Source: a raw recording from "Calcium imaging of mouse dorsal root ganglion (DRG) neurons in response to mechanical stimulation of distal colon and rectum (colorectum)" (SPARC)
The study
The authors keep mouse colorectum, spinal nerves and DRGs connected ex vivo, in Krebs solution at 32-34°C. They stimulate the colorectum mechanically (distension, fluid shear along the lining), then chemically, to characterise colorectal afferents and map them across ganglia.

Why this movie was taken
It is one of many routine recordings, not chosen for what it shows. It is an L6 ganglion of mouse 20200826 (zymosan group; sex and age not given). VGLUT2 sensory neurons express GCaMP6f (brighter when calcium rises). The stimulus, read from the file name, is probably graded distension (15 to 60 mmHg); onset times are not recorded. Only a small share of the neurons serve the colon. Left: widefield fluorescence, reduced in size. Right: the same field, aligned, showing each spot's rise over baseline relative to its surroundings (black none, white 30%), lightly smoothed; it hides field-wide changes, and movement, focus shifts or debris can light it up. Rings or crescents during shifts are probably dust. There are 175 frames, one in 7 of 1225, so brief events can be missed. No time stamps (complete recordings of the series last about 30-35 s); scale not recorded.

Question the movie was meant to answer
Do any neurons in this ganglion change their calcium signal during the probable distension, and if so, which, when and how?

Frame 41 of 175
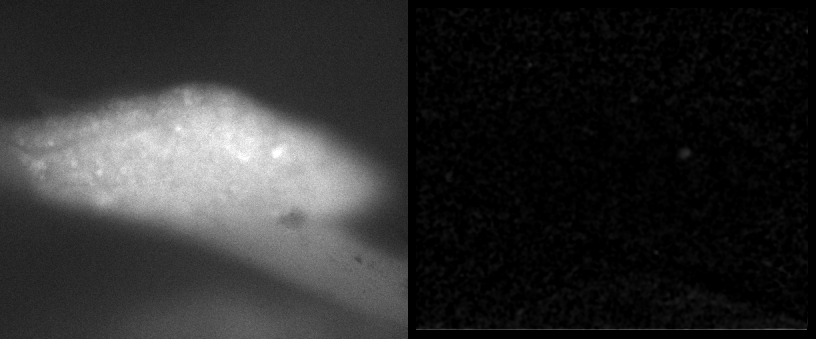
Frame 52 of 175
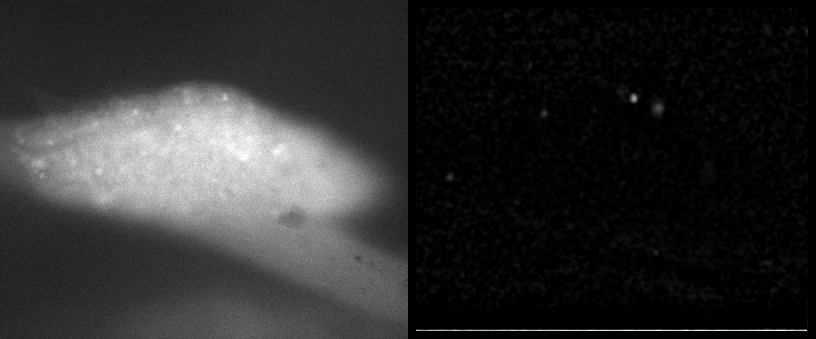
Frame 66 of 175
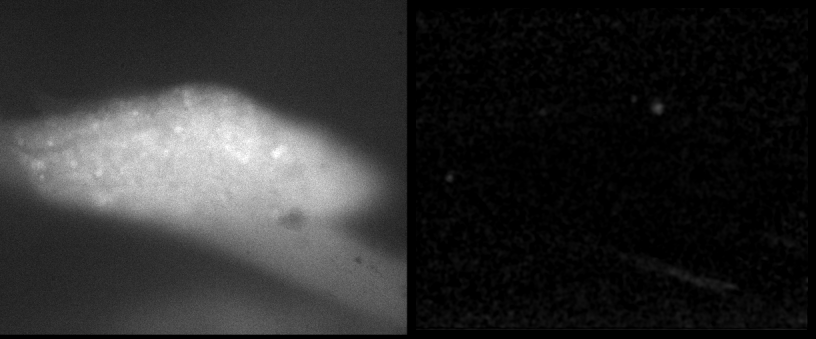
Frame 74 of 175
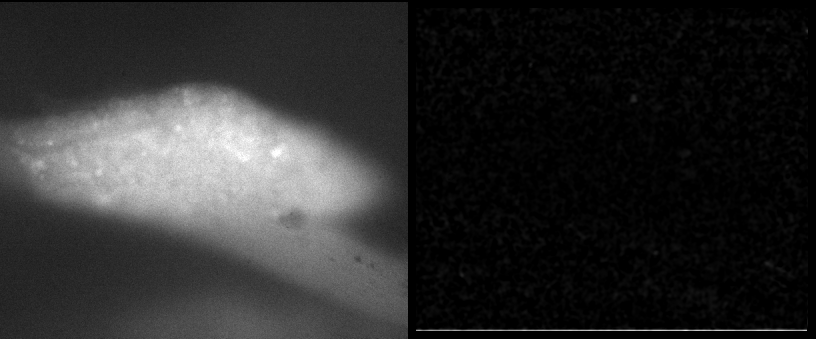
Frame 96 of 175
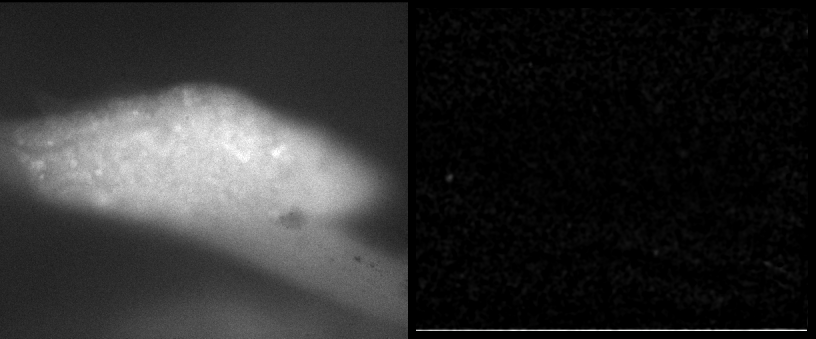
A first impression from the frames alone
Marginal neurons rise together after the second and fourth slides and fall with or after the returns. Seen: the three compact somata rise within about 1 s of the second and fourth slides, assuming a 30-35 s recording. Most of the climb happens after the tissue has stopped moving. In the fourth slide the signals hold, then survive the snap-back and decay over 1-4 s. Known: GCaMP6f decays over about a second or more once spiking stops. Inference: these are stretch-driven afferents, because the decays outlast the movement and the same cells are dark at a similar position in the third slide. Colonic origin is not shown.

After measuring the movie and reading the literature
Two gut-stretch cells skip the third step
In a mouse sensory ganglion still wired to the colon, two of five responding nerve cells light up during the second and fourth of four probable pressure steps but barely during the third; the signals look like real calcium responses rather than movement, but why the third step is weak is untested, and one of the two cells showed the same pattern in a second recording.

No pressure trace, nerve cut, gut label or calcium-insensitive control exists for this file, so the cause of these signals and their colonic origin are inferred.

The ganglion slides and holds four times, about 24 frames per hold. The source describes four 5-s steps of 15, 30, 45 and 60 mmHg, and a 35-s file would make these holds ~4.9 s. Which pressure belongs to which slide is not recorded.

All 3 of the 3 named cells brighten in slides 2 and 4, 12-15 SD above 114 control peaks in slide 2. They reach half-height 2-4 frames after the move and outlive the snap-back by 1-2 s. At nearly the same tissue position n4 gives 0.3, 9.7 and 1.6% in slides 1, 2 and 3, which movement alone does not explain. The evidence is not one-sided. Circular shifts of the step pattern give p 0.034 for n3 and n4 and 0.109 for n2, one control peak exceeds 5% in slide 2, and single-frame jumps at the snap-back show several percent of movement error.

The first reading needs two corrections. Only 2 of 3 cells (n3, n4) are near-dark in slide 3; n2 answers all four slides. And n3 fades during the second hold, before the tissue returns.

In Lyr1, probably a separate trial of the same ganglion, n4 repeats the pattern, and two other cells show it; n2 and n3 do not repeat. In three further movies 0 of 150 peaks each show it, but that test missed a known responder and is weak.

The projection and processing are unlikely to have made it. I measured the left panel, not the contrast-normalised one, with three mask sizes. Keeping one frame in 7 can miss short transients but cannot create second-long plateaus. Local-surround subtraction can shift amplitudes at the tissue edge, where n3 and n4 lie, mainly in slide 4. Widefield light from out-of-focus cells may mix neighbours, n3 and n3b above all.

Ordinary stretch-sensitive afferents, recorded by the hundred in PMC7991386 and PMC6513768, explain the responses. The skipped step fits neither published distension class. It may reflect a weaker stretch: 4 of 4 slide-2 responders in Lyr1 drop to under a third, and the ganglion moves less there. But in the main movie only 2 of 5 drop so far, and the third slide is as large as the second. Adaptation and true non-monotonic coding remain open, for one ganglion only.

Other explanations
Movement or focus artefact as the main cause: about 5%. Against: position-matched comparison, decay after the return, controls. For: several-percent jumps at the snap-back. Sharpness falls only from 7.0 to 6.7 in slide 4, a coarse measure.
Traction on nerve or ganglion rather than gut: about 5%. For: slide 4 pulls most. Against: n3 and n4 answer slides 1 and 3 little although these move the tissue almost as far as slide 2.
Coincident spontaneous activity: about 2% for n4, which repeats; higher for n3, which has brief transients outside the two slides and does not repeat.
For the skip only: adaptation or desensitisation after step 2, about 25%; n3 does fade within hold 2, and step 4 would need to overcome it. True non-monotonic coding by single afferents, about 13%. Unknown or mixed, the rest. A pressure order other than rising counts as a stimulus explanation and cannot be tested without the log.
Lyr1 and Lyr2 as one trial on two cameras (the rig can do this): unlikely, because displacement differs and n4's step-2 shape differs. The brightness correlation away from steps (r -0.08, 88 frames) adds little, since sensor noise may dominate. If they were one trial, n4 would be one response seen twice.

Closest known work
Nearest, opened: PMC7991386 (passages and one long section): same rig, indicator, stimulus and kind of response; its distension classes keep responding at every pressure above threshold. Left as new: only the skipped third step in 2 cells here and in Lyr1, cause unknown. PMC6513768 (opened, passages and Results): 791 colorectal afferents, 90.8% in L6, same 5-s steps, return to baseline in 1-2 s as here; no skip in the passages read. PMC3791392 (opened, passages): afferent endings in mouse colon fire to maintained stretch with muscle paralysed; endings, not somata, and no graded skip in what I read. PMC5149602 (not opened, abstract only): stretch-induced relaxation of colonic smooth muscle; a possible mechanism, untested.

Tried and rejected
A high-pass brightness correlation first suggested that Lyr1 and Lyr2 were simultaneous (r 0.61); it vanished away from steps (-0.08), so it was movement. The first Lyr1 null was inflated by an edge outlier at (6,6); a check replaces it (113 peaks, edges removed). n3 and n2 correlate poorly between the movies (r 0.14 and 0.25; n4 0.89): n2 is out of focus or silent in Lyr1, and the cell at n3's matched position (226,110) answers slide 1 instead (9.9/1.1/1.5/0.7%). n1 does not follow the slides (circular-shift p 0.83). The n2 decay fit was unusable. Variance peaks near y = 324 (Lyr2) and y = 15 (shear movie), and (7,166) and (5,5) in a check, lie at image borders. A check's end-of-file baseline suppresses cells still active at the end, so it is a weak negative.

